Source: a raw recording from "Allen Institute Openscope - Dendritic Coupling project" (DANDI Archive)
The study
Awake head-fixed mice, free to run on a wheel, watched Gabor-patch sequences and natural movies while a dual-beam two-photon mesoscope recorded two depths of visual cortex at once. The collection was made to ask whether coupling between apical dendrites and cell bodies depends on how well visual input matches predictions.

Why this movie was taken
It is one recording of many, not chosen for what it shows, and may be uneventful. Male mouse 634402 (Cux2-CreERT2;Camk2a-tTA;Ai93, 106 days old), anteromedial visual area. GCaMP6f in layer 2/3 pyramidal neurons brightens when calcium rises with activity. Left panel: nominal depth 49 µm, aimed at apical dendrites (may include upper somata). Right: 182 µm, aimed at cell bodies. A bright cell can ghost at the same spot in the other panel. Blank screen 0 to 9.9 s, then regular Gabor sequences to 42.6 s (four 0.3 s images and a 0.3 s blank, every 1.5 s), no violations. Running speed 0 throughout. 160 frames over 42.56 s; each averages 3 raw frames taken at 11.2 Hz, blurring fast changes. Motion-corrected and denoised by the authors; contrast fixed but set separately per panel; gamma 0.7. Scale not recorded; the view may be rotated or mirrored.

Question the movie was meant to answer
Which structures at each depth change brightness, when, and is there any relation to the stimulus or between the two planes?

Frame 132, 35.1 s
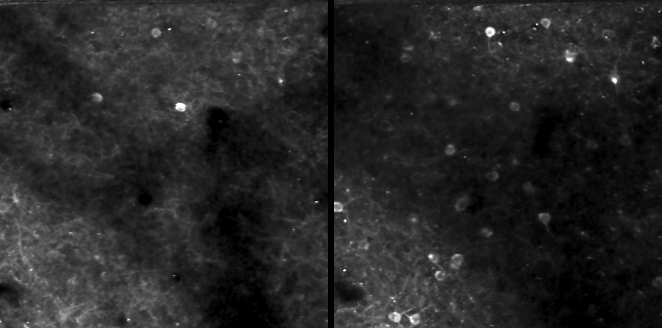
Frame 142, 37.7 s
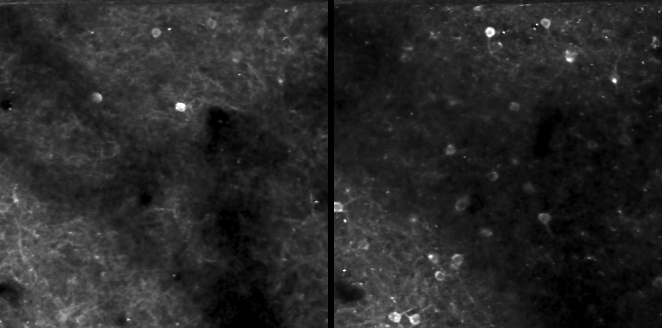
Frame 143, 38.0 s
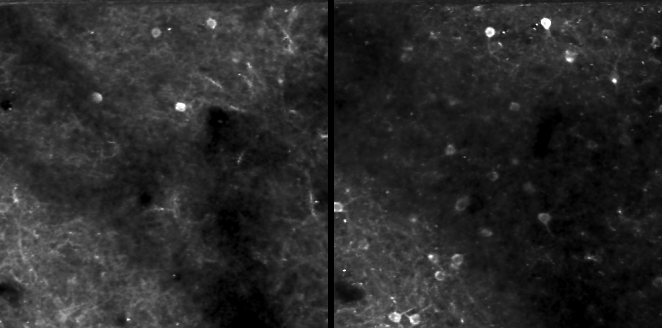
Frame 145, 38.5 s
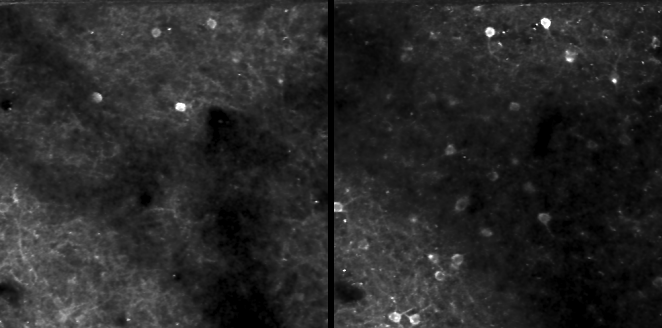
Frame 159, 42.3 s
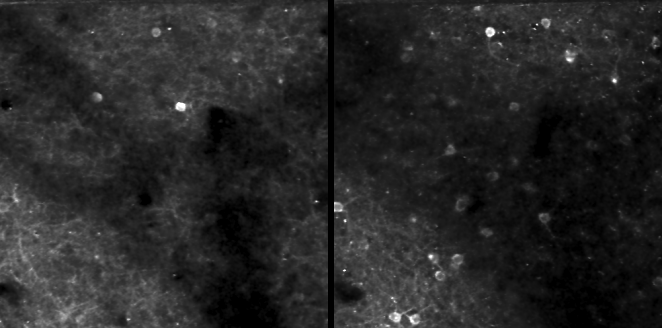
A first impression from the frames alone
Many separate shallow segments flare together in a roughly radial arrangement, as one tuft might. Seen: at 38.0 s a branched process, several oblique stretches, the curved process by the vessel, a short piece over the shadow, a short piece at the panel edge and the upright edge process all brighten, then fade together by 38.5 s. In the close-up many of them seem to point loosely toward a common area beyond the vessel. Inference: this would fit a single apical tuft radiating from one trunk and invaded by a spike or regenerative event. The co-active soma lies well to one side of that area, so the parent may be another cell, perhaps outside the deep plane. The radial impression is judged by eye; several dendrites sharing an input remain possible.

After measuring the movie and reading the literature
Scattered dendrite pieces probably form one neuron's tuft
Separate-looking dendrite pieces that flash together in a mouse's visual cortex point towards one spot and flash together again in a recording of the same mouse at 105 instead of 106 days of age, so most are probably branches of one neuron whose cell body was not seen, although some pieces sometimes brighten without the others.

At 38.0 s a group of thin processes in the shallow plane brightens together and fades within about half a second. The flare is real: thirteen pieces reach robust z 12-30, with no motion or repeated frames to explain it. The question is whether they are one neuron's tuft.

Two tests were needed, convergence and recurrence. The pieces aim at a small region beyond the vessel shadow better than random rotations at all four thresholds, p 0.03 or less, while six other dendritic events do not converge. The result weakens at the loosest threshold when pieces are dropped. A stricter test fixes the focus from this movie and applies it to a recording of the same mouse at 105 days instead of 106: at frames 109 and 152 the pieces point to it, p 0.003 or less.

Nine regions drawn from frame 152 of that recording light 9/9 in the present event, 9/9 at its frame 109 and 7/9 at 132. There is no match in another mouse; in this mouse four weeks later there is none either, with poorer anatomical match.

Evidence against comes from the first reader's own criterion, independent activation. In 5 of 9 examined events only 1-4 regions light, one edge process fires alone at frame 26, and outside the events the regions of the present movie correlate at only 0.15. Overlap with other cells, branch-specific activity or a smaller signal could each explain this. In the present event 6 of 9 regions, not 9, also match in shape. Further shallow and deep pieces active at 38 s do not recur, so several cells were active then.

The bright deep soma is not the likely parent: it is silent in both full repeats and lies off the convergence lines. Its shallow twin fits crosstalk.

Best reading, about 80%: most pieces belong to one tuft whose soma lies outside the deep field or below it (inferred). Mechanism is untested.

Could processing have made it? A single optical plane breaks a continuous tuft into pieces, which is part of the explanation. Averaging three raw frames hides any order within 0.27 s, and the authors' denoising may smooth time courses; neither would place the same processes in two separate recordings. The short excerpts limit the count to one mouse and nine events.

Multi-branch co-activation is known in layer 2/3 (PMC6821494) and layer 5 (PMC6974354). Only the instance is new. Practically, recurrence across recordings can group shallow regions, and a soma that fires with them once should not be paired with them.

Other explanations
1. Several neurons sharing an input, about 13%. For: partial events in 5 of 9, weak correlation outside the events (0.15 in main), unrelated cells and pieces firing at 38 s. Against: 9/9 recruitment in two repeats without the extra pieces or the soma, and convergence on a fixed focus.
2. One tuft plus a second cell's process: probable as an addition. The edge region (320,135) fires alone at 3996 frame 26 with its usual shape (0.94) and is the strongest at frame 62. The deep edge spot (326,108) is also active then, and in main 133 and 156 without the full set.
3. Branch-specific activity in one tuft: also fits the partial events; cannot be separated from rival 2.
4. Tuft of the co-active soma: under 3%; directions do not point to it and it is silent in the repeats.
5. Motion, display or crosstalk artefact: under 2%. Crosstalk does explain the shallow soma spot (L/R correlation 0.93) and probably the piece at (258,254).
6. Vessel-organised local anatomy giving false convergence: about 2%; the local-orientation null gave p 0.040 and 0 of 150 draws.

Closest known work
Nearest: PMC6821494 (opened, passages): in layer 2/3 motor cortex neurons most dendritic transients coincide with multi-branch events, likely mostly back-propagating spikes; independent ones are rare. Same: cell class and multi-branch recruitment. Different: motor cortex, reference soma or trunk imaged.
PMC6974354 (opened, passages): layer 5 V1 tuft branches correlate at 0.92, 3% of transients branch-specific. Different: layer 5, single neurons reconstructed. My regions are less coherent than this.
PMC7001879 (opened, passages): tuft-wide events in layer 1 apical dendrites, barrel cortex; warns that one putative tree may be two synchronous cells.
PMC10192216 (opened, passages): apical dendrite ROIs of this mouse line matched across days, not tuft geometry.
PMC10860604 (opened, passages): somata and dendrites, not the same neurons.
PMC11677229 (abstract opening only): layer 5 tufts through learning.
Left as new: only this instance, a layer 2/3 tuft in area AM inferred from convergence and recurrence in two recordings of one mouse.

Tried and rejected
Motion and repeated frames and saturation. The co-active soma as parent. Splitting pieces by decay: fast pieces also recur and too few remain for a convergence test. Line-scan timing of onset: rho 0.35, p 0.19, inconclusive. A trunk spot in the deep plane: none found. Gabor phase: 1.11, 1.01, 1.17 and 0.52 s of the 1.5 s cycle; four events cannot decide. My earlier ten-region count included one region at (18,198), far away and excluded in a check.

